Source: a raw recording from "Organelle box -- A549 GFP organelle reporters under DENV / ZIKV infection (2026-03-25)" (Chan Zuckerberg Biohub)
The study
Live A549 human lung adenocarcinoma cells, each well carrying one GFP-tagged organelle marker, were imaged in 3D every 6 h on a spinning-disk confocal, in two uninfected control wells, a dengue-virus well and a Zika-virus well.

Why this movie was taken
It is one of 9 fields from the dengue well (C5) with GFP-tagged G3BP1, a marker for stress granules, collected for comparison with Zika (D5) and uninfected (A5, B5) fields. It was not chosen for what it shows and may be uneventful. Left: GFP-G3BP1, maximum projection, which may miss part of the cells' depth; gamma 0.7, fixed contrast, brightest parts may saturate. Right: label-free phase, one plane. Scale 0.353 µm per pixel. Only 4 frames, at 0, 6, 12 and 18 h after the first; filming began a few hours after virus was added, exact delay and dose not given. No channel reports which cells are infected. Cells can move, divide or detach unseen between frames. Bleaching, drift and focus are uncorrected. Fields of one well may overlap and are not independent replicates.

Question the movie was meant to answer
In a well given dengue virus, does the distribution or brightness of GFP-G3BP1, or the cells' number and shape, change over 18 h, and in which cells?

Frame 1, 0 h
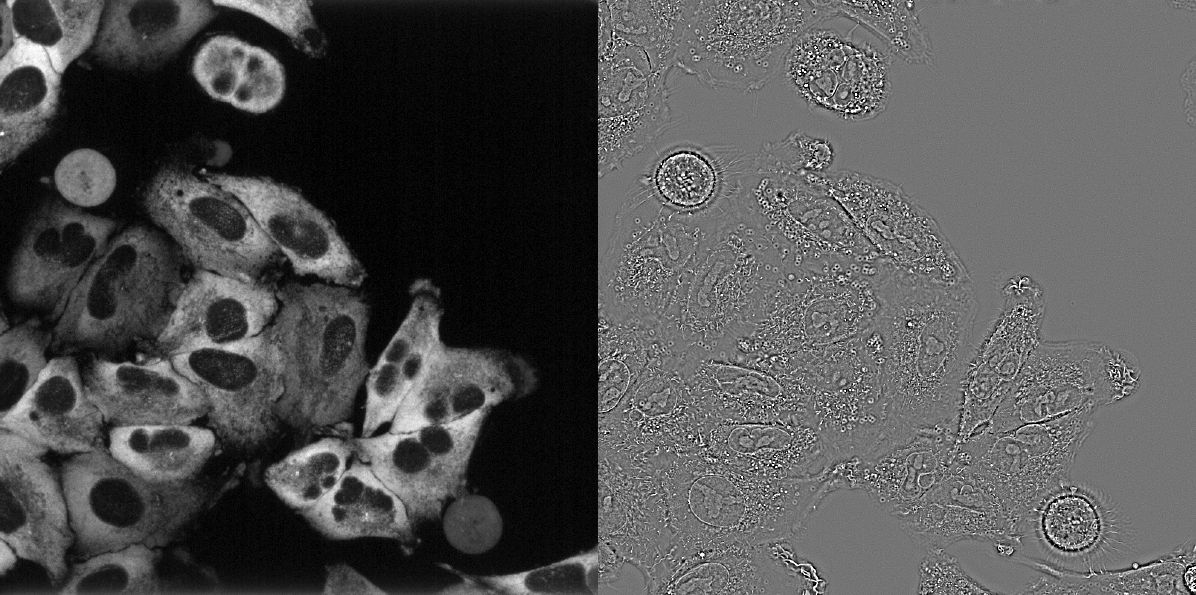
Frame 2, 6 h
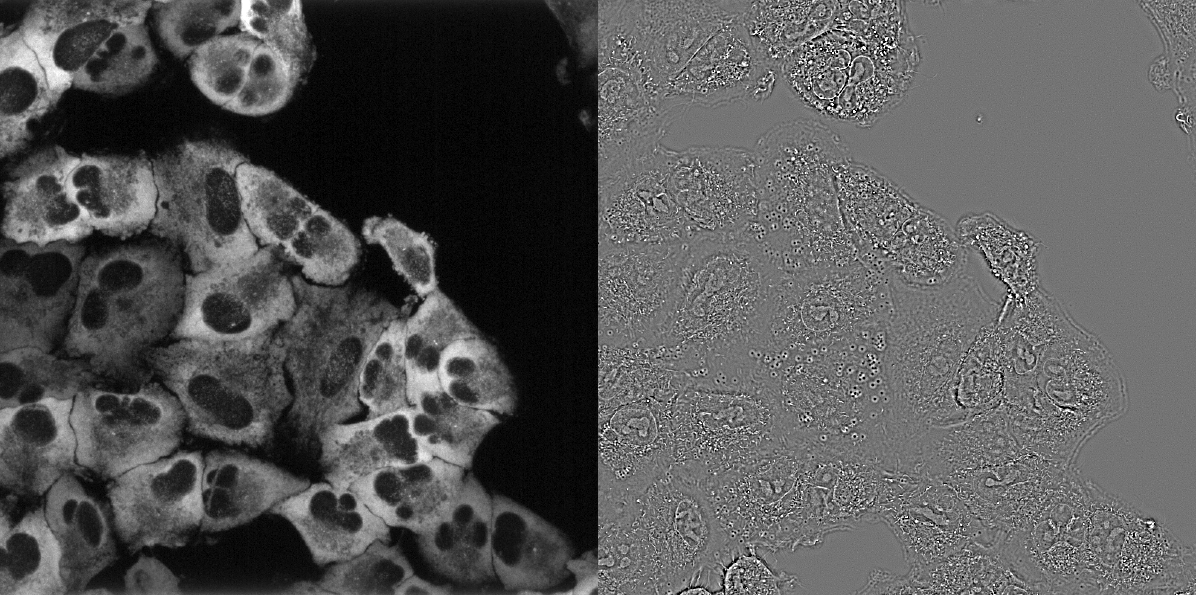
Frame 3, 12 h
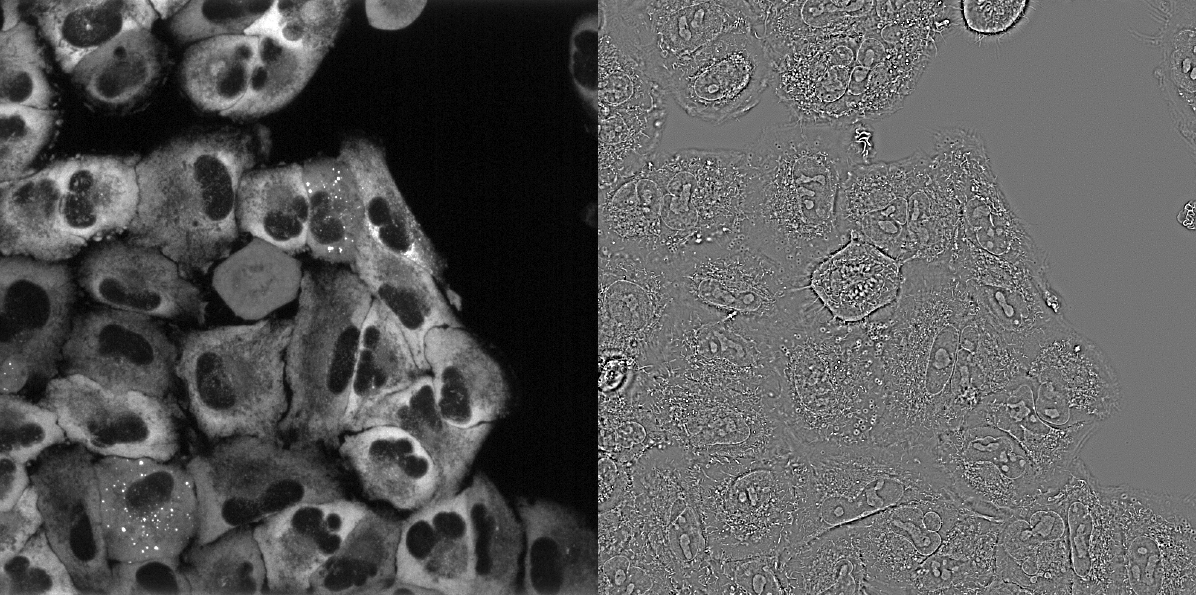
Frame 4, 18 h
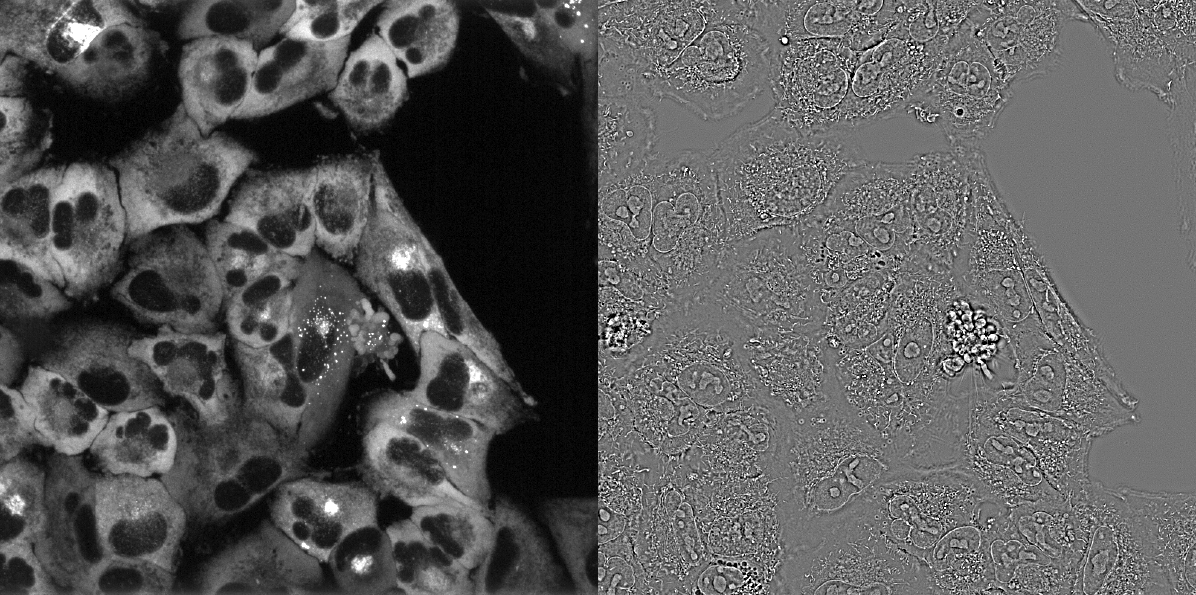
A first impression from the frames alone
G3BP1 puncta are probably lost within 6 h while the cell stays attached. Seen: both sites full of round puncta at 12 h hold attached cells without abundant round puncta at 18 h, while other cells have gained them. At the lower site the neighbours seem unchanged and the notes report a brighter dispersed signal. Inference: the response may be a pulse and not a one-way step to death, so a snapshot would undercount the cells that ever responded. Granules that come and go are reported in dengue-infected liver cells, as cited in the notes. Identity across a 6 h gap is not certain.

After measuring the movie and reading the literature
Granules vanish from some surviving dengue-exposed cells
In a dengue-treated well, three of eight followed cells full of bright G3BP1 droplets at 12 hours seem to have lost most of them six hours later while still attached, but no image was taken in between, so it is likely rather than proven that they are the same cells.

Two things the claim needs could not be tested: following the cells between frames 6 h apart, and showing which cells are infected or what the droplets are. What follows is therefore about likely, not proven, cells.

At 12 h two cells here are full of bright round G3BP1 droplets in a smooth, rather dim cytoplasm. At 18 h the same two places hold attached cells almost without them: 24 spots to 1 and 9 to 0, with a detector scaled to each cell's cytoplasm. The detector still works at 18 h, since the neighbouring dim cell gains droplets (0 to 17) and frame sharpness is unchanged. Diffuse G3BP1 rises at both sites (0.278 to 0.345, 0.317 to 0.374).

A cell in another field of the well repeats this: 24 to 2, cytoplasm 0.325 to 0.378. Across the eight dengue sites I could follow from 12 to 18 h, three lost at least 75% of their spots, three kept or gained, and two fell partly, one of them with a large perinuclear patch. So this is a minority outcome. In one Zika field the same fall occurred in 1 of 16 site-intervals, and that cell lay partly outside the imaged depth. That case shows that the projection can imitate loss. It is unlikely for the lower cell, whose nucleus and cytoplasm stay well separated, and less securely excluded for the edge cell, whose nucleus is hazier. The uninfected field opened has no clusters of round puncta.

Evidence against my reading: the lower nucleus crossed its slot and covers more area at 18 h; that cell contracted and its total signal fell; the droplets held only 5-7% of measured signal, so release alone does not account for the brightening; and several Zika sites brighten without loss. I put reversal within 6 h in some cells at about 70%. 'Pulse' goes further than the data: no reliably imaged cell goes through a cycle.

The finding is largely expected. Sporadically oscillating stress granules are reported in dengue-infected Huh7 cells (PMC5225315), and granules dissolve during other infections (PMC13497286). One point changes the interpretation: in wild-type A549, double-stranded RNA gives small round RNase L-dependent bodies that carry G3BP1, not canonical stress granules (PMC7008361, PMC10830107). If these droplets are such bodies, their loss is less expected; I did not find it in the passages read. Imaging every few minutes with a nuclear label, PABPC1 to separate the granule types, an infection marker and RNase L-knockout cells would decide it. The record reports nothing on this and has no paper.

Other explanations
1) Replacement or mis-tracking (about 15-20%). For: 6 h gap, lower nucleus moved and looks larger, edge cells migrate. Against: slot and neighbour order kept at the two main sites and the DENV_3 site. The 18 h punctate cell below the edge pair is not the displaced edge cell: a dim elongated cell is there from 0 h.
2) Puncta outside the projected depth (about 8%; higher for the edge cell). For: the Zika flat cell shows projection can produce exactly this (13 to 0), and the edge nucleus is hazy. Against: lower nucleus and cytoplasm well separated (0.092/0.365), neighbours show sharp puncta, frame sharpness flat.
3) Gathering into a perinuclear patch (about 30%; overlaps the main explanation as an end state). For: faint speckle in the lower cell, patch in DENV_3 d, and DENV_3 e (15 to 10 with a large patch). Against: no patch in the edge cell.
4) Mitotic dissolution (about 5%). Against: one nucleus and no obvious daughter pair at 18 h.
5) Bleaching, gamma or saturation (under 2%). Against: fixed contrast, diffuse signal rises, neighbours gain puncta. Saturation hides peak height but not disappearance.

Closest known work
Nearest opened: PMC5225315 (Roth 2017; passages): states that the authors' earlier work found few, sporadically oscillating stress granules in dengue-infected Huh7 cells, and saw none with eIF3B. Same: dengue, granules that come and go. Differs: liver cells, other marker; the A549 passages seen concern translation. Left as new: only the same kind of loss for GFP-G3BP1 droplets in single A549 cells of a dengue well, of unknown granule type.
PMC3873964 (Ruggieri 2012; tried, not in the open collection): known here only through title and citation; likely primary report of oscillation.
PMC7008361 (Burke 2020; passages): wild-type A549 given double-stranded RNA form only small round G3BP1-containing RNase L-dependent bodies; RNase L shrinks preformed stress granules to that size in U-2 OS. Differs: poly(I:C); no loss of the bodies in passages read.
PMC10830107 (passages): G3BP1 in A549, rRNA cleavage after dengue and Zika; no tracking of granule loss in passages read.
PMC11234502 (review, passages): RNase L-dependent bodies in flavivirus infections; for SARS-CoV-2 asks whether condensates cycle so that snapshots undercount, the same logic.
PMC13497286 (passages): live G3BP1-GFP imaging of granules dissolving as coronavirus and alphavirus infections proceed.
PMC8857493 (abstract only): a flavivirus recruits VCP-NPL4 to disassemble stress granules.

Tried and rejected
Whole-frame blur, bleaching and contrast change as causes (flat sharpness, diffuse signal up). Displacement of the edge cell into the punctate cell below it. The Zika cell that seemed to lose and regain puncta as proof of a cycle: its nuclei are outside the projection at 12 h. Cytoplasmic texture did not separate the states (CV 0.142-0.157 in the three losing cells before and after). Absolute low threshold replaced by a cytoplasm-scaled one because it counts mottled cytoplasm. My first, by-eye statement that nearly all Zika cells keep puncta was replaced by counts, where one site, Zika 6-12 D (0 to 15), was not punctate by the detector at the start. Brightening as a specific sign of loss: weakened, since several Zika sites brighten while keeping puncta. DENV_2 6-12 h cell not trackable. The other two allowed control fields and Zika_5 were not opened within the 5-movie limit.

